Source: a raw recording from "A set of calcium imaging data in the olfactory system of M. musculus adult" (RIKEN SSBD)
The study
In vivo two-photon calcium imaging of the adult mouse olfactory system, from sensory neurons in the nose to mitral/tufted cells in the olfactory bulb, comparing activity during nasal airflow and during odors at several dilutions.

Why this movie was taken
It is one of a series of odor recordings. The mouse is alive and tracheotomized, with artificial sniffing (one cycle per 0.6 s, inferred). The odor is citral 1:100 (dilution inferred from the file name). GCaMP3 reports calcium in mitral/tufted cells, probably their dendrites in glomeruli (inferred). Both panels show the same 509 x 509 µm field. Left: fluorescence in gray. Right: dF/F against the mean of 48-53 s; black no change, red +30%, yellow +80%, white +150% or more, blue -25%, cyan -50%. 88 frames, 0.429 s apart, cover 39.9-77.3 s of an 81 s recording. Stimulus times were not recorded; onset near 55 s is inferred from signal timing in sampled trials of the series. Frames are a 3-frame running mean, without motion or bleaching correction; single sniffs are not resolved and fast flicker or banding may be aliasing.

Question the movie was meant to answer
Does calcium in this field change around the time of the odor, and if so where, when and in which direction?

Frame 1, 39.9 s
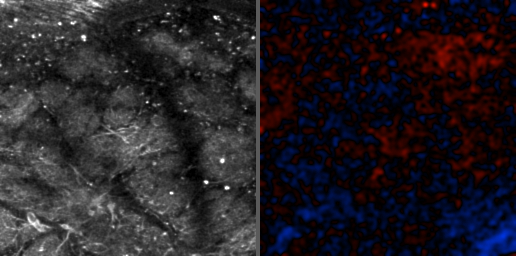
The glomerular layer of a living mouse's olfactory bulb is at rest before the odor. Round, textured territories, many tens of micrometres wide, are probably glomeruli, where mitral and tufted cells spread their GCaMP3-filled apical dendrites. Bright fibres crossing between them are probably dendrites, and the dark channels are probably blood vessels, which hold no indicator.

From other work, each glomerulus collects axons from sensory neurons expressing one odorant receptor. Their glutamate excites the mitral/tufted tufts, while periglomerular and other interneurons inhibit them. Calcium here therefore reports the balance of excitation and inhibition, and it can rise or fall. Airflow alone can also drive the sensory neurons, some of which are mechanosensitive, so artificial sniffing probably keeps some rhythmic input running. Citral will test which glomeruli change on top of that drive.

For now, no glomerulus stands out with a strong response. Calcium signal sits slightly above the later 48-53 s reference in one broad patch of glomeruli and slightly below it in a patch at the opposite side of the field, with speckle elsewhere. These weak, diffuse differences could be slow fluctuation in ongoing activity, but slight tissue movement or bleaching would look similar.

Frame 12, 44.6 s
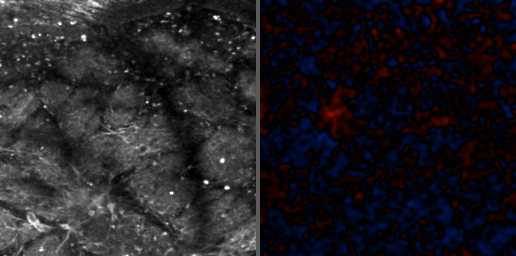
Mitral and tufted tufts are still at rest before the expected odor, with only weak, brief calcium fluctuations. The broad patches seen at the start were gone within a second, and the low one turned positive at 40.8 s and again near 42.0 and 43.8 s. A cycle of about 1.5 s is what the slow scan would make of a 0.6 s sniff. Airflow drive therefore fits better than the slow drift or bleaching I suggested, and the tissue hardly shifts sideways meanwhile, by less than about 0.2 µm, so lateral movement is an unlikely cause. Sniff-locked activity without odor is known in bulb neurons from other work [PMC7378796].

Other small rises appear at different places: faintly over the large round glomerulus across the vessel at about 41.6 s, in the central fibre-rich territory near 43.3-43.8 s, and now, more compactly, in a glomerulus on the near side of the vessel. This last patch, about +7% on average and up to +13%, roughly matches one glomerulus and does not follow the sniff cycle. It may be a spontaneous burst in sister cells, which share receptor input and are coupled within their tuft, though a chance fluctuation is possible.

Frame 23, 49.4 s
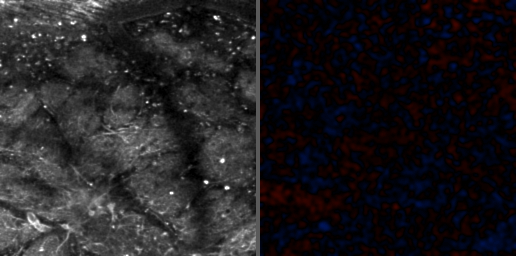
Mitral and tufted tufts are back to weak fluctuation, with no sustained response before the odor. The glomerulus that rose at 44.6 s is fainter at 45.5 s and near reference from 45.9 s. A short burst in sister dendrites, followed by calcium clearance, would explain this. However, averaging spreads even a one-frame event across neighbouring frames, so the fade does not measure true decay, and a fluctuation is not excluded.

Glomeruli at the edge of the field next to the large vessel behave differently: their calcium is up near 45.5, 46.8 and 48.5 s, and lower or mixed between. That roughly 1.5 s rhythm is what a 0.6 s sniff aliases to at this scan rate. Its phase shifts steadily from glomeruli scanned early to those scanned late, as one sniff sampled line by line would do, and the tissue shows no sideways movement at that rhythm. Airflow probably drives these tufts at every sniff. The swings are only a few percent here because averaging passes about a fifth of this rhythm.

At 49.4 s only a faint band of dendrites is raised. The calm is partly built in, because the reference period has begun.

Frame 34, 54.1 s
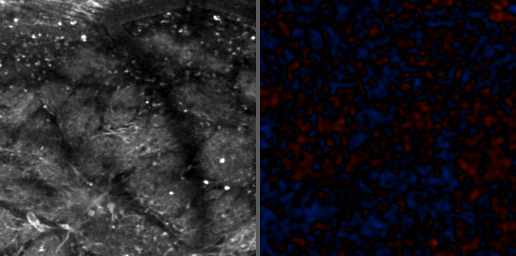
Mitral and tufted tufts remain at baseline just before the expected odor, with no glomerulus holding a clear response. The dendritic band that was raised at 49.4 s falls below reference by 51.9 s and is still patchily low at 54.1 s. Its calcium may have fallen as excitation eased or local inhibition grew, but its earlier high also lifts the mean it is compared with. Small ups and downs about every 1.5 s ride on that slow fall, so the sniff rhythm probably reaches this band too, more weakly than the edge glomeruli.

Other changes are brief: several central glomeruli rise together at 51.1 s, and the fibre-rich territory dips at 53.2 s. The fibre-rich territory has followed the same 1.5 s cycle through the pre-odor period, so these changes probably report common airflow drive rather than one receptor's input. The field barely shifts, by about 0.1 µm or less, which makes lateral tissue movement an unlikely cause.

At 54.1 s the large round glomerulus across the vessel is faintly raised, by about +2%, too weakly to call odor-evoked.

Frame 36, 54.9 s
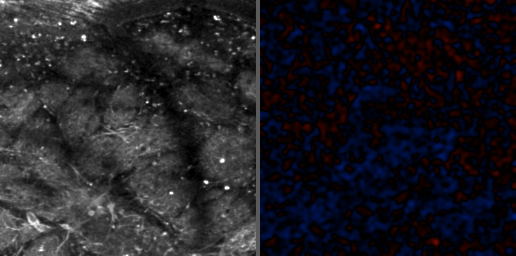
Mitral and tufted tufts still show no clear odor response, although the expected onset is now very close. Calcium in the central fibre-rich territory slips from near reference at 54.1 s to about 3% below it at 54.9 s. It also dipped at 53.2 s, and this territory has risen and fallen about every 1.5 s throughout the pre-odor period, as an aliased sniff would. The dip is therefore probably a trough in airflow drive and need not involve citral; local inhibition within each sniff may shape it.

Beyond the large vessel, glomeruli move slightly the other way, from patchily low at 54.5 s to faintly raised at 54.9 s. Opposite signs fit the same rhythm, because each scan reaches these glomeruli at a different moment of the sniff. The changes are only one or two percent, close to noise. The large round glomerulus across the vessel loses its faint rise, which weakens the case for an early odor response there.

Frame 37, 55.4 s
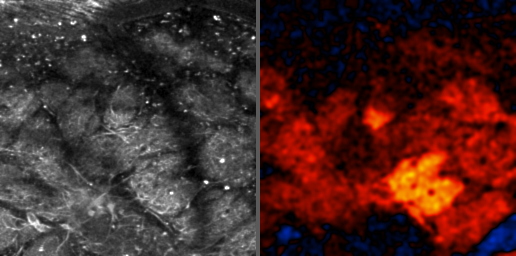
Mitral and tufted tufts now begin a strong, spatially patterned response, almost certainly to citral given its timing. One glomerulus beside the large vessel jumps from reference to about +50%, and +60% in its brightest parts, filling a sharply bounded territory in both panels. Citral-sensitive sensory neurons probably converge there and release glutamate onto sister dendrites. Because three frames are averaged, a step this size implies that the newest scan alone rose by roughly 150%.

A bright spot inside this glomerulus stays fixed and appears as a hole in dF/F, which argues against movement and suggests its own light barely changes. A compact fibre-rich patch beneath the small round glomerulus also rises strongly, to about +35-45%, possibly one subset of dendrites.

Many other glomeruli rise more weakly together, from broader receptor activation, shared airflow drive or out-of-focus light. A sharply bounded corner glomerulus falls by about 10%, as does a small patch near the looped structure. Their ongoing activity may be inhibited or lose sensory input, though one frame cannot establish this.

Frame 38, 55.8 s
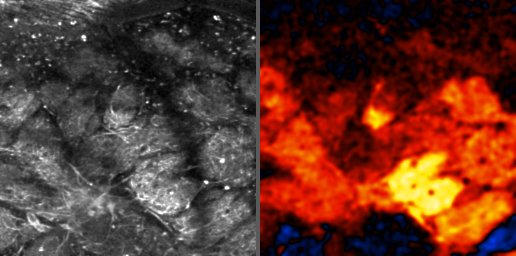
Citral-driven excitation is strengthening and spreading in mitral and tufted tufts, still unevenly. The leading glomerulus passes +80% and exceeds +100% in places, while its neighbour across the dark channel climbs to roughly +50-60%. Averaging could stretch one abrupt rise over these frames, so this need not be slow recruitment.

Beneath the round glomerulus, the fibre-rich patch reaches about +60-80%, and a thin process running from it along the glomerulus's edge now rises too. Much of that glomerulus stays weaker, supporting a response in a subset of dendrites, perhaps from one or a few cells.

Glomeruli across the vessel and on the opposite side reach about +40-50%, probably through less sensitive receptors. A pocket raised by only about 10% lies between the opposite side and the leader, which argues against out-of-focus light or uniform movement as the main cause.

The corner glomerulus holds near -10%. Lateral inhibition or loss of sensory input could cause this; these averages share raw frames, so it is only partly independent confirmation of the fall.

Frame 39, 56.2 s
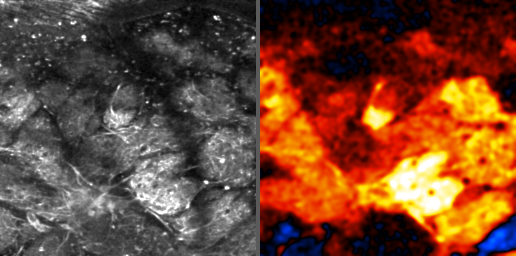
Citral-driven excitation keeps building in mitral and tufted tufts, and the differences between glomeruli sharpen. The leading glomerulus now averages about +125% and reaches +150% in places, and glomeruli across the dark channel, across the vessel and at the opposite side rise to roughly +55-75%. The leader's near-even steps over three frames are what a three-frame average makes of one abrupt jump, so its dendrites were probably recruited within a single scan.

Beneath the round glomerulus, the fibre-rich patch reaches about +100%, and a bead on its thin process reaches about +60% while the rest of that glomerulus stays far weaker. Process and patch rising together strengthens the idea of one or a few cells' dendrites being strongly driven.

The poorly responding pocket persists, so the drive remains selective. The corner glomerulus roughly doubles its fall, from -10% to about -20%, and the patch near the looped structure also deepens. Suppression growing with excitation fits interneuron-mediated inhibition, but reduced sensory input would look the same; in other work, suppressed mitral/tufted calcium is nearly always matched by suppressed glutamate input [PMC8059884].

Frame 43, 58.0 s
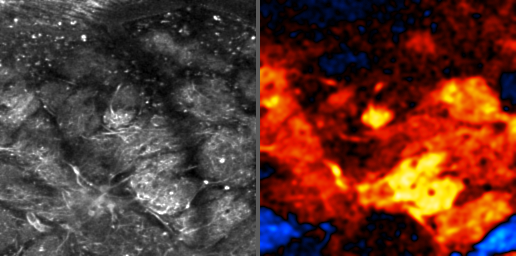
The citral response in mitral and tufted tufts has passed its peak, while suppression deepens and spreads. The leading glomerulus holds near +150% in its brightest parts until about 56.7 s, then falls to roughly +85-105% by 58.0 s, and most other excited glomeruli weaken too. Sensory adaptation or growing GABAergic inhibition, including inhibition of sensory terminals, could reduce the drive. The odor ending is also possible, since its timing is unknown.

One beaded process between the excited territories does the opposite, climbing from about +70% to +100% by 57.1 s and holding there as its surroundings fade. It probably belongs to a cell with later firing or slower calcium accumulation; the field has not shifted measurably, so movement is unlikely.

Near the looped structure, the low patch widens into a broad territory at about -20%, deeper at its core, and the corner glomerulus sinks from about -20% to -30%. These averages share no raw frames with 56.2 s, so suppression is now independently confirmed. Its growth as excitation wanes fits sustained inhibition, but reduced sensory input is at least as plausible, because glutamate input usually falls together with mitral/tufted calcium [PMC8059884].

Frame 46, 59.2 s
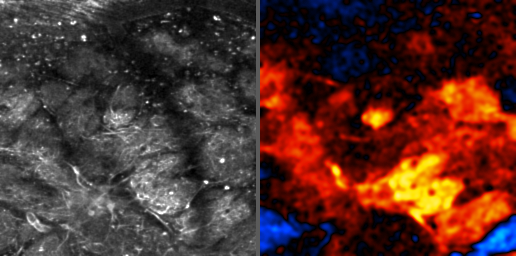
Mitral and tufted tufts have settled from the early peak into a slowly fading citral response, with excitation and suppression running side by side. The leading glomerulus slips only slightly, holding near +90% over 1.2 s. Elsewhere, GCaMP3 signals typically fall substantially within about a second once firing stops, so input or firing probably continues. That weakens my suggestion that the odor had ended and favours adaptation or inhibition as the cause of the earlier drop.

Moderately driven glomeruli lose more: the one across the vessel slides from about +70% to +55%, and weaker neighbours thin out. Weaker receptor activation may sustain less firing as inhibition builds.

The bead on the thin process along the round glomerulus falls to near baseline by 59.2 s, while its patch stays clearly raised. Thin processes can clear calcium quickly, but a slight focus shift is possible. The late-rising beaded process now fades too.

The two suppressed territories stay near -25 to -30%, so inhibition, or reduced input, persists.

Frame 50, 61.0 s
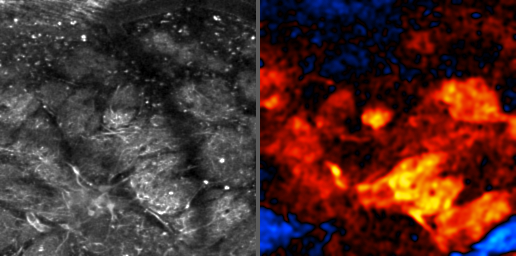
Mitral and tufted tufts hold a patterned citral response, with the weakest excitation now fading most clearly. The leading glomerulus slips to roughly +60% on average, about +80% in its brightest parts, while the one across the vessel stays near +45-55% and the patch beneath the round glomerulus remains clearly raised. The earlier slide has thus slowed, which fits adaptation or inhibition settling against continued input. The weakly driven large glomerulus across the vessel thins toward reference by 61.0 s, probably as its smaller input no longer outweighs inhibition.

A glomerulus beside the round one, weakly excited since the onset, keeps a raised wedge of its tuft at about +25-30%. The wedge shrinks near 59.2-59.7 s and widens again at 60.1 s, when the leader also recovers slightly. The shared swing fits the aliased sniff rhythm now riding on the odor response, so this is probably steady weak drive rather than late recruitment.

The two suppressed territories stay near -30% in the corner and -20% by the looped structure, so suppression outlasts the early excitatory peak by several seconds.

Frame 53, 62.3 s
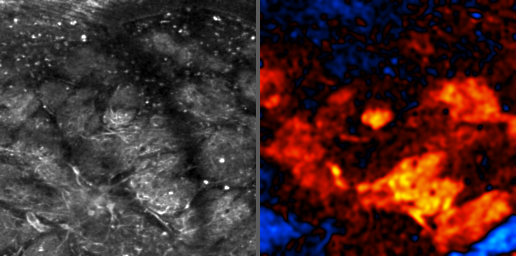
Mitral and tufted tufts keep their citral pattern while excitation eases slowly. The leading glomerulus slips from roughly +80% to +70% in its brightest parts, and the one across the vessel loses a little too. The weakly driven territory between them thins further toward reference. The small patch beneath the round glomerulus barely changes, so its dendrites probably still receive strong drive. Such gradual, unequal loss fits continuing input under adaptation or inhibition better than odor removal.

The wedge of tuft beside the round glomerulus stays raised through 61.8 s, then shrinks at 62.3 s. Its area has swelled and shrunk about every 1.5 s since 59.7 s, in step with small swings in brighter glomeruli, so each sniff probably renews a weak drive here and the shrinkage need not mean that its dendrites have dropped out.

The corner stays near -30% and the territory by the looped structure near -20%. They do not deepen as excitation falls, and fixed bright spots keep their brightness, which argues against bleaching or a uniform focus drift as the main cause of the decline.

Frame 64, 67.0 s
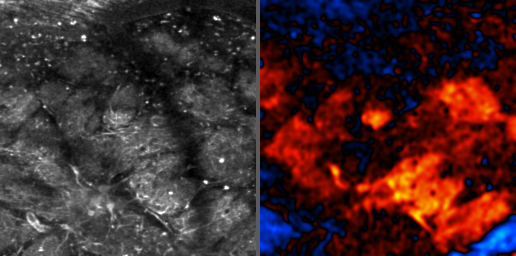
Citral-driven activity in mitral and tufted tufts declines very slowly, with its spatial pattern intact nearly 12 s after it began. The leading glomerulus eases from about +70% to +60% in its brightest parts, and the one across the vessel slips only slightly. The small patch beneath the round glomerulus, steady until now, also drops, from about +50% to +40% on average, so even its strongly driven dendrites lose some drive. This gentle, shared decline probably reflects slow sensory adaptation or sustained inhibition under continued input; odor removal should bring a steeper fall. In other work, habituation of glomerular responses over tens of seconds was traced to weaker peripheral input [PMC4585128].

The glomerulus beside the round one widens again at 63.1 s and stays weakly raised at about +15-25%, swelling and shrinking with the sniff rhythm. Its dendrites probably receive weak, sniff-paced drive near the balance with inhibition.

The poorly responding pocket falls from a few percent above reference to near zero without steady suppression. The two suppressed territories stay near -30% and -20%, so inhibition or reduced input persists.

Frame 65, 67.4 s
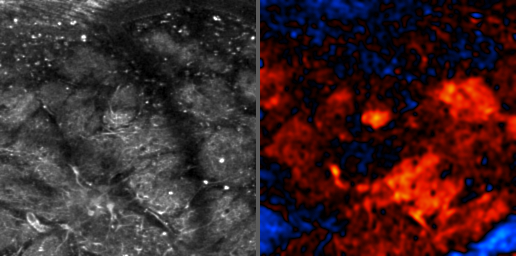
Citral-driven activity in mitral and tufted tufts falls abruptly in several glomeruli, breaking the slow decline of the last few seconds. The leading glomerulus drops from about +60% to +45% in its brightest parts in one step. Its neighbour across the dark channel loses a similar amount, and the territory on the opposite side of the field, already slipping at 67.0 s, nearly halves again. Two of the three averaged raw frames are shared, so the newest may have fallen about three times as far.

This is the steeper fall I expected from odor removal, so sensory drive may be ending. A trough in aliased sniffing is still possible from a single step.

The small patch beneath the round glomerulus and the glomerulus farther along the vessel barely change. Each scan reaches them slightly before the leader, by about 0.1 s, so they may simply have been sampled before the loss.

The first signs of release appear with it. A broad territory across the dark channel, nearly silent through the odor, rises from about +6% to +12%, and suppression near the looped structure begins to lift, while the corner stays near -25%. Opposite changes argue against uniform dimming.

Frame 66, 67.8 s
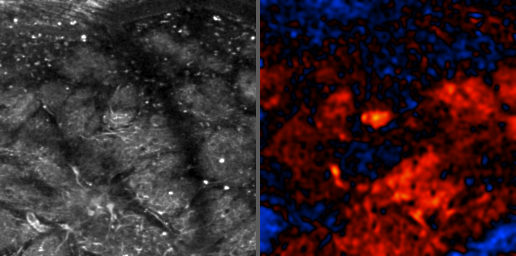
Citral-driven excitation keeps draining from mitral and tufted tufts, and suppression lifts, as expected if odor input is ending. The leading glomerulus slips from about +45% to +35% in its brightest parts, and its neighbour across the dark channel halves again. The glomerulus farther along the vessel, spared at 67.4 s, now falls by about a third; the scan reaches it earlier than the leader, so its apparent delay need not be biological. The averages overlap, so one abrupt loss could contribute to both steps, and an aliased sniff trough is not yet excluded.

The corner glomerulus eases from -25% to about -15%, and the low territory near the looped structure breaks up at its margin. Calcium moving back toward reference from both sides fits inhibition relaxing with the excitation that recruits it, or suppressed sensory input returning.

Other tufts gain calcium. The broad territory across the dark channel, almost unresponsive to citral, climbs to about +17%, and an edge glomerulus beyond the vessel doubles from about +10% to +20%. These rises start as the leader falls, so they probably begin an off-response. The small patch beneath the round glomerulus stays near its earlier level.

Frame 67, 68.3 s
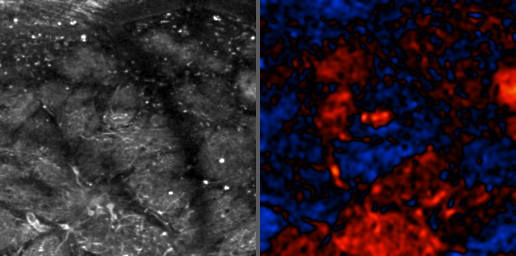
Citral-driven excitation is collapsing in most mitral and tufted tufts, as expected if the odor has ended. The leading glomerulus falls to about +10%, and glomeruli at the opposite side drop slightly below reference. This average shares no raw frames with 67.0 s, so the loss since then is independently confirmed, and a fall this deep and widespread is far larger than the sniff-paced swings seen before.

The poorly responding pocket, the central fibre-rich territory, the large glomerulus across the vessel and fields on the far side now dip weakly below reference. Inhibition outlasting the excitation could cause this undershoot, but reduced airflow drive or sensory adaptation would too.

A different set of tufts takes over. The broad territory across the dark channel that citral hardly excited reaches about +20%, and +30% in places; the edge glomerulus climbs to about +30-40%; and a glomerulus near the fluctuating one starts to rise. Release from inhibition could explain these rises. The patch beneath the round glomerulus finally eases to roughly +20-30%. The two suppressed territories have shrunk to about -10%.

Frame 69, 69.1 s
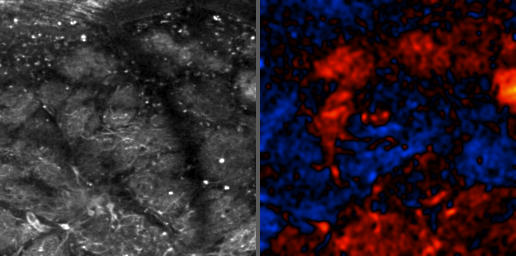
Mitral and tufted tufts are moving from the fading citral response into a different pattern, probably an after-response to odor removal. The leading glomerulus is now scattered around reference, and the patch beneath the round glomerulus drops to about +10%, breaking into separate beads as the drive to its dendrites wanes.

Other glomeruli gain activity. The fluctuating glomerulus and its neighbour reach about +17%, with parts near +25%, a group across the large vessel rises from near reference to about +10%, and the edge glomerulus strengthens from about +30% to +40%. The territory across the dark channel peaked near 68.3 s and already eases. Such off-responses, distinct from the odor pattern, are known in mitral/tufted glomeruli and may come from release of odor-evoked inhibition [PMC13066794].

The corner glomerulus loses its suppression and turns weakly positive, as lifting inhibition would predict. Relief is not general, however: the large glomerulus across the vessel and the central fibre-rich territory stay about 10% low, and part of the low territory near the looped structure persists. Opposite changes argue against uniform dimming, and fixed bright spots hold their brightness, so tilt is unlikely.

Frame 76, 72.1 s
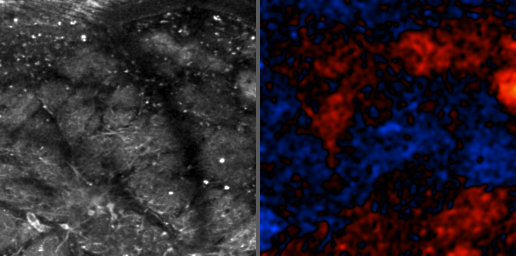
Mitral and tufted tufts settle into a slower post-citral state, as the last odor-driven excitation clears and the after-response splits into brief and lasting parts. The patch beneath the round glomerulus loses its remaining beads between 70.0 and 70.9 s, well after the leading glomerulus reached reference. Its dendrites probably kept residual drive or cleared a larger calcium load more slowly.

The fluctuating glomerulus eases from about +17% to +11%. Its neighbour and the territory across the dark channel fade further, each to about +6-7%, as a rebound from inhibition might. The edge glomerulus stays near +35% and the group across the large vessel stays raised, swinging with the aliased sniff rhythm, and the glomerulus that sharply borders the large suppressed one becomes active again at about +10%. These tufts may receive continuing airflow drive or lingering odor input.

The central fibre-rich territory and the large glomerulus across the vessel remain near -10%, deepening no further. Lasting inhibition or weakened input fits. Focus drift is less likely, because fixed bright spots keep their brightness and the field shifts sideways by less than 1 µm.

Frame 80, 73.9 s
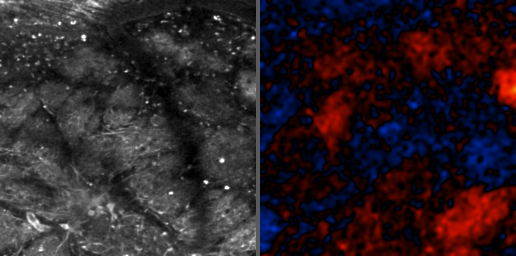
Mitral and tufted tufts begin to recover from the weak suppression left after citral. The central fibre-rich territory eases from about -9% to -4% and breaks up by 73.9 s, and the large glomerulus across the vessel eases slightly, to about -8%. Inhibition probably relaxes here, or airflow drive returns.

Recovery is local. A small fibre-rich strip beneath the round glomerulus and the edge tissue near the looped structure remain low. The leading glomerulus, now free of odor drive, turns faintly positive.

After-activity also continues: the fluctuating glomerulus dips near 73.0 s, then climbs back to about +13%, while the glomerulus sharply bordering the large suppressed one reaches nearly +20%. The upper group across the vessel ebbs at the same time, and the edge glomerulus eases slightly. The bordering glomerulus and the upper group both swing about every 1.5 s, and the scan reaches them about half a sniff apart, so their opposite changes probably show one airflow rhythm sampled at two phases, not separate trends.

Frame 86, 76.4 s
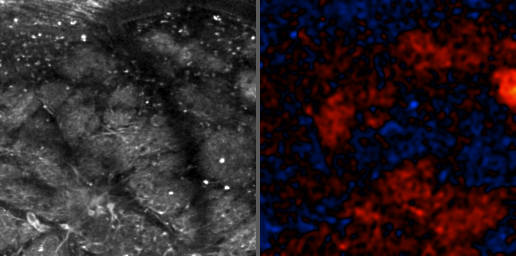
Mitral and tufted tufts keep reorganising after citral, and the leading glomerulus becomes weakly active again. From faintly positive at 73.9 s, its calcium climbs between 75.2 and 76.0 s to about +9%, up to +20% in places, and holds at 76.4 s, so renewed airflow drive or release from inhibition may be exciting its dendrites. The small round glomerulus and the patch beneath it also rise, by about 5%. A thin streak near the leader's margin brightens too, though a slight shift of a fibre could do that.

The glomerulus bordering the large suppressed one drops from about +18% to +11% by 75.2 s, partly rebounds at 75.6 s and weakens again, while the upper group across the vessel rises and falls out of step with it. Such swings fit the roughly 1.5 s aliased sniff rhythm. The fluctuating glomerulus stays near +12%, and the edge glomerulus remains strongest, near +30%, so their after-activity is lasting.

Recovery of the central territory stalls near -4 to -5%, flickering with the same rhythm, and the large glomerulus across the vessel eases slowly from -8% to -5%. Inhibition and input therefore probably still move toward balance.

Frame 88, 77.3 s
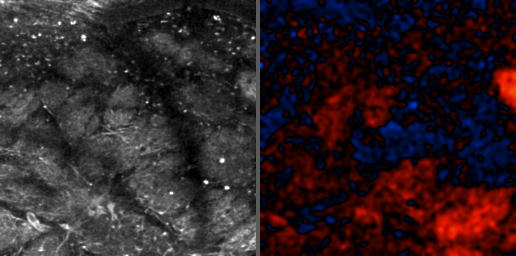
Mitral and tufted tufts end the movie still unsettled, about 9 s after citral drive collapsed. The glomerulus bordering the large suppressed one climbs over two steps from about +11% to +22%, with parts at +30%, filling its tuft up to that sharp border. Its highs near 73.9, 75.6 and now 77.3 s are about 1.7 s apart, roughly the aliased sniff period, so airflow probably drives it, though the recording stops before a peak is established.

The upper group across the vessel does the opposite, fading to near reference. The scan reaches it almost half a sniff earlier, so the same airflow rhythm would give it the opposite phase. The fluctuating glomerulus stays near +10%, as do the leading glomerulus and the small round one, and the edge glomerulus remains strong at about +33%. The corner and the tissue near the looped structure turn weakly positive. The central territory and the large glomerulus across the vessel are only about 4% low, so recovery is close but not complete.

Overall, citral excited some glomeruli, suppressed others, and was followed by a different pattern. Fixed bright spots and a nearly still field make movement or focus drift an unlikely main cause.

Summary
In the olfactory bulb, sensory axons excite mitral/tufted tufts within glomeruli while local interneurons inhibit them; GCaMP3 reports the resulting dendritic calcium. Before about 55 s, tufts showed only weak fluctuations, many repeating about every 1.5 s, as a 0.6 s sniff aliases in this scan. Their phase shifts line by line with the scan and the tissue does not move with them, so airflow probably drives them.

At 55.4 s several glomeruli rose together, led by one beside the large vessel that reached about +150% in places near 56.2-56.7 s. The corner glomerulus fell about 10% at first and 30% by 58.0 s, when a territory near the looped structure had joined it at about -20%. Excitation dropped by 58.0-59.2 s, then declined slowly to about +60% in the leader's brightest parts (+45% on average) at 67.0 s, probably through adaptation or inhibition under continuing odor input.

From 67.4 to 69.1 s the leader collapsed to reference, probably because odor ended. As it fell, tufts that citral had hardly excited became active: first a broad territory across the dark channel and an edge glomerulus, then others. The response beneath the round glomerulus lasted until about 70-71 s. The corner lost its suppression, central territories sank about 10% and mostly recovered, and full baseline had not returned by 77.3 s.

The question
Yes: calcium changes around the expected odor time, in both directions and in specific glomeruli. Rises begin at 55.4 s, peak near 56.2-56.7 s and last about 12 s; decreases accompany them in the corner glomerulus and near the looped structure. A different pattern starts at 67.4 s, as the response collapses.

The other citral trial of this field gives nearly the same maps during the response (correlation about 0.97) and after it (about 0.93), with a response of the same 12 s duration. The movie therefore answers where, when and in which direction clearly, but only partly for cause. Stimulus times were not recorded, averaging blurs onset by about a frame, and no air-only control is available. Fixed bright spots stay steady and the field shifts by 1 µm or less, so movement and focus drift explain little.

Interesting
1. An edge glomerulus is near reference at 61.0 s, only about +8% by 65 s, but rises to about +40% at 69.1 s and is still near +33% at 77.3 s; a territory across the dark channel peaks at +20% near 68.3 s and fades. Both recur in the other trial. They are probably off-responses, known in mitral/tufted glomeruli [PMC13066794], through release from inhibition or lingering odor. Varied odor duration with logged valve times would test whether they follow odor offset.

2. A patch beneath the round glomerulus responds strongly while most of that glomerulus stays weak, and outlasts the leader. It may be a subset of sister dendrites, or a separate small glomerulus. I am sure of the sharp difference, which repeats, but unsure of the anatomy. A focal stack, sparse labelling and labelled sensory axons could decide.

3. Suppression holds near -30% and -20% while excitation wanes, in sharply bounded tissue. Lateral inhibition is possible, but in other work suppressed mitral/tufted calcium is nearly always matched by suppressed glutamate input [PMC8059884], so reduced sensory input is at least as likely. Imaging sensory terminals alongside dendrites, with local GABA-receptor block, would separate them.

